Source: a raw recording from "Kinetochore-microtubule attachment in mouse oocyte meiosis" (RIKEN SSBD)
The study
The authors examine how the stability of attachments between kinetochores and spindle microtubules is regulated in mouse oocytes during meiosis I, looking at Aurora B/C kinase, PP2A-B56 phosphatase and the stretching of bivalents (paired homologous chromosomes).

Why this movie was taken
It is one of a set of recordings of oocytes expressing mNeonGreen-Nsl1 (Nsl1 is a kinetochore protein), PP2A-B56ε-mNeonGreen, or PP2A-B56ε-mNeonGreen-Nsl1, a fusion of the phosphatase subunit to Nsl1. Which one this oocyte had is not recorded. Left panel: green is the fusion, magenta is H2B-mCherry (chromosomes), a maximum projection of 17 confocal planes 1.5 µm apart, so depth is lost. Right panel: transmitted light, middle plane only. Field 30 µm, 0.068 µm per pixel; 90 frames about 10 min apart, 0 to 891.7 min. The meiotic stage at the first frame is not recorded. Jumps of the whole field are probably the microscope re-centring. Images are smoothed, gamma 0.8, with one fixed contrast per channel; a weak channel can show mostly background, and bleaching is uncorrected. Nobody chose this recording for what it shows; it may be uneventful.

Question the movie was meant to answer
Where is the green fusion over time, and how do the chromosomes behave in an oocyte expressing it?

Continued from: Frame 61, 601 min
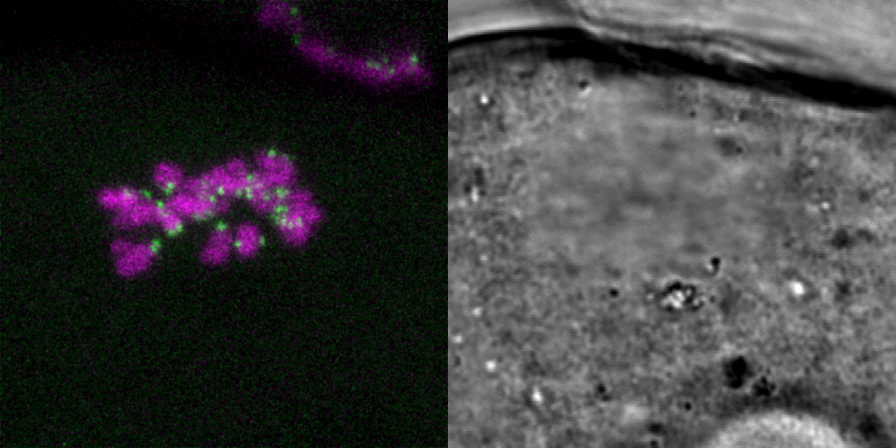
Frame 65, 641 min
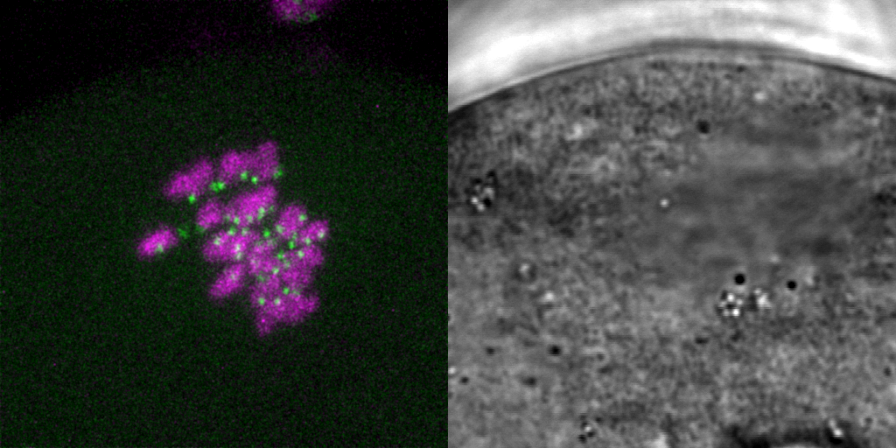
The meiosis II chromosomes first spread apart, then gather again, probably as a second spindle starts to organise them. The arc opens from about 15 to 19 µm by 611 min, with many chromosomes separate around a chromatin-poor interior, then draws in to about 13 µm by 631 min and holds. By 641 min many bodies lie roughly parallel in an oblique, loose band. This is not yet a plate: a row on the polar body side stands apart, and one chromosome remains isolated.

Most outer chromosomes point their fusion-marked kinetochores inward, with arms trailing outward. Mouse chromosomes carry the centromere at one end, so this fits kinetochores being drawn toward microtubules while the arms are pushed outward. Closely paired dots are probably sister kinetochores, but projection hides whether they face opposite poles. Smooth, faintly streaked cytoplasm supports a forming spindle without a clear outline. The fusion holds steady on kinetochores, while its diffuse cytoplasmic signal rises about 1.7-fold over these 40 min, as if new protein were accumulating.

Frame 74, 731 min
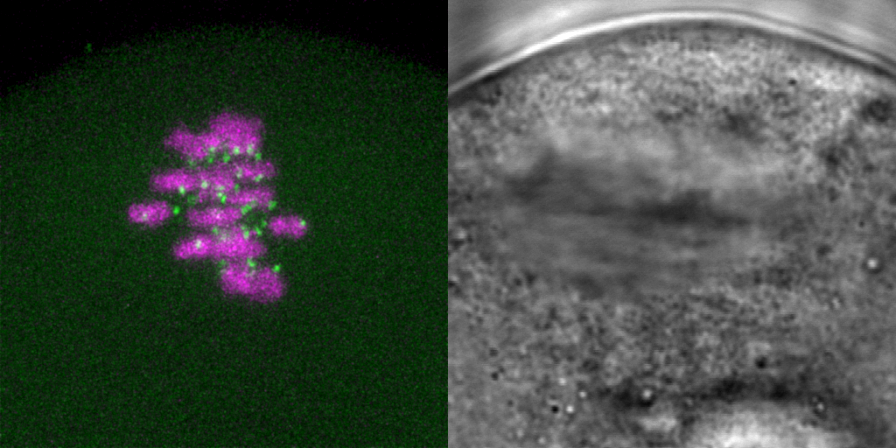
The oocyte's second meiotic spindle is now lining its chromosomes up into a rough metaphase II-like band, the order missing at 641 min. Parallel streaks in the smooth cytoplasm, clearest at 721–731 min, run along the nearby cell surface and probably mark spindle fibres. Most chromosomes lie parallel to them, in a band crossing this axis.

Alignment is slow and uneven. Chromosomes remain staggered over 12–13 µm along the axis until about 701 min; most then gather within roughly 8–9 µm by 731 min. One body strays to one side at 671 min and rejoins by 701 min, but at 731 min a chromosome still projects on each side, so congression is incomplete.

The fusion remains at kinetochores, mostly within the band and facing inward on its outermost chromosomes. Sister bi-orientation is likely but unresolved. The cytoplasmic fusion signal roughly doubles over this interval and now exceeds its level at 0 min. The rise is steady while the medium outside the oocyte stays dark, which favours continued translation outpacing loss over a focus change. There is no anaphase II, as expected without fertilisation.

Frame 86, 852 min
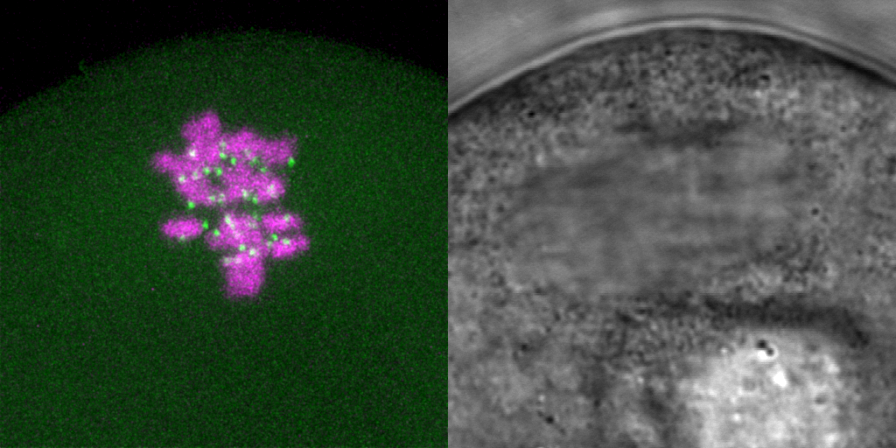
The oocyte remains in meiosis II without anaphase, and its chromosomes loosen before gathering into another uneven band. The rough alignment at 731 min does not hold: one body stays out to the side through 812 min, mostly rejoining by 832 min, while another strays on the opposite side at 792 min and is drawn in later. Such excursions fit attachments that are still being lost, regained or unequally pulled, although only the chromosomes' positions are visible.

At 812 min the group opens into a ring about 13 µm wide, its fusion-marked kinetochores mostly facing the hollow, then narrows to about 9 µm by 832 min. The ring could be real spreading, or a plate seen partly end-on as the spindle tilts; the streaks in the smooth cytoplasm are also less distinct then, so tilt is plausible. By 852 min these streaks again cross the band, favouring a persisting bipolar spindle.

The fusion remains at kinetochores throughout, but without a control oocyte it cannot be blamed for the unsteady alignment.

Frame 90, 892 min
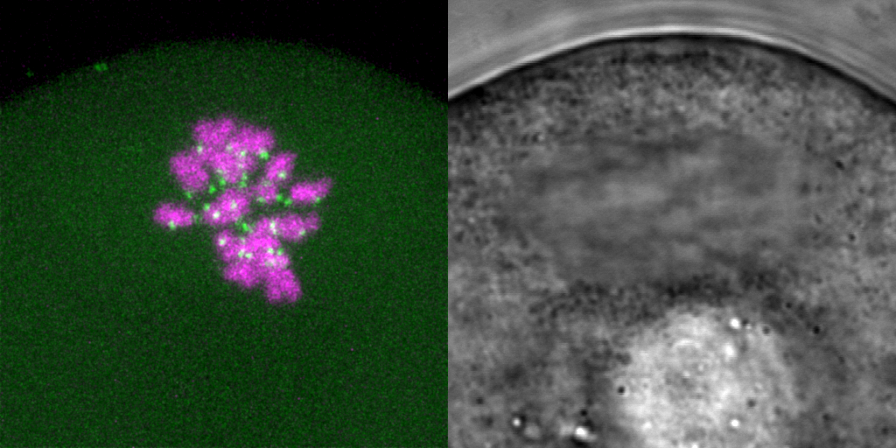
The oocyte stays in meiosis II, and its spindle still does not hold every chromosome at the middle. Alignment improves, then slips: by 872 min most chromosomes form a band of parallel bodies, with streaked, granule-free cytoplasm running across it, but by 882 min the band opens around chromatin-poor gaps and widens from about 10 to 12–13 µm, closing only slightly by 892 min. The streaks blur as it opens, as they did at 812 min, so spindle tilt could again contribute. One chromosome, however, stands apart on the same side from 862 min onward, favouring a genuine alignment fault, perhaps from unequal or unstable attachment.

There is no anaphase II. Unfertilised mouse oocytes normally arrest at metaphase II because Emi2 restrains APC/C, but here incomplete alignment could also keep the checkpoint active.

The fusion has remained at kinetochores from nuclear breakdown through one completed anaphase to this point. Without the construct's identity or a control, its effect on alignment stays unknown.

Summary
This oocyte completed meiosis I and entered meiosis II. At 0 min it was in prophase arrest, with the fusion concentrated in probable centromere clusters. The nucleus broke down at 40–50 min, probably through Cdk1 activation, and the clusters lost about four-fifths of their fusion signal in the same step. Bivalents condensed and spread around what was probably a microtubule ball by about 150 min. They then turned without aligning until 220–240 min, when homologous kinetochores began to be pulled apart along a shared axis, as expected when a spindle becomes bipolar. Bivalents first dispersed along this axis (260–281 min), then gathered into a staggered band (371–501 min) that never became a single plate.

Homologues separated between 501 and 511 min, about 7.7 h after nuclear breakdown, probably when separase cut arm cohesin. One set entered the polar body, and the retained set compacted by 571 min, then reopened from 581 min without rebuilding a nucleus. Meiosis II chromosomes formed rough bands at about 731 and 872 min that later loosened. There was no anaphase II by 892 min, as expected without fertilisation.

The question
The movie answers the question partly. Location is clear: the fusion marks probable centromere clusters and nucleoplasm before nuclear breakdown, then kinetochore dots through meiosis I, anaphase and meiosis II, on aligned and misaligned chromosomes alike. Its amount there changes: the summed kinetochore signal roughly doubles between 130 and 371 min, falls by about 40% relative to H2B-mCherry by 531–551 min, and returns by 571 min. The cytoplasmic pool fades to near background during meiosis I and rises from the end of anaphase I.

Chromosome behaviour is also visible: bivalents bi-orient and stretch (240–371 min), align incompletely and segregate (511 min); meiosis II alignment stays unsteady. Projection and cropping prevent checking equal segregation. With the construct unknown, microtubules unlabelled and no identified control, the movie cannot show whether PP2A-B56 at kinetochores caused any of this or changed attachment stability.

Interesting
1. Bivalents stretched before they congressed, dispersing along the axis at 260–281 min. In mouse oocytes spindle elongation is known to stretch homologues, which then align (PMC12457643); here elongation may also have carried them outward. I am fairly sure of the order, less of the cause. Test: image labelled microtubules and poles while tracking kinetochore pairs in 3D, in control and fusion-expressing oocytes.

2. A small body had fusion signal only at its poleward tip (351–471 min), and another lay beyond the band at 501 min; anaphase still followed. They could be early-separated homologues tolerated by the checkpoint. Confidence is low, because thin connections or overlap could be missed. Test: trace the original z-stacks, count chromosomes after anaphase and image Mad2.

3. Kinetochores gained fusion during meiosis I while the cytoplasmic pool shrank, then lost some at anaphase as that pool began to recover; by about 731 min it exceeded its starting level. A sister oocyte, construct also unknown, shows the same collapse at nuclear breakdown and the same cytoplasmic fall and rise. Changing kinetochore binding plus cell-cycle shifts in synthesis or degradation could explain this. The trends are clear, the causes a guess, and bleaching may add to the early cytoplasmic fall. Test: block translation or the proteasome at defined stages and measure both pools, with photobleaching recovery at kinetochores.

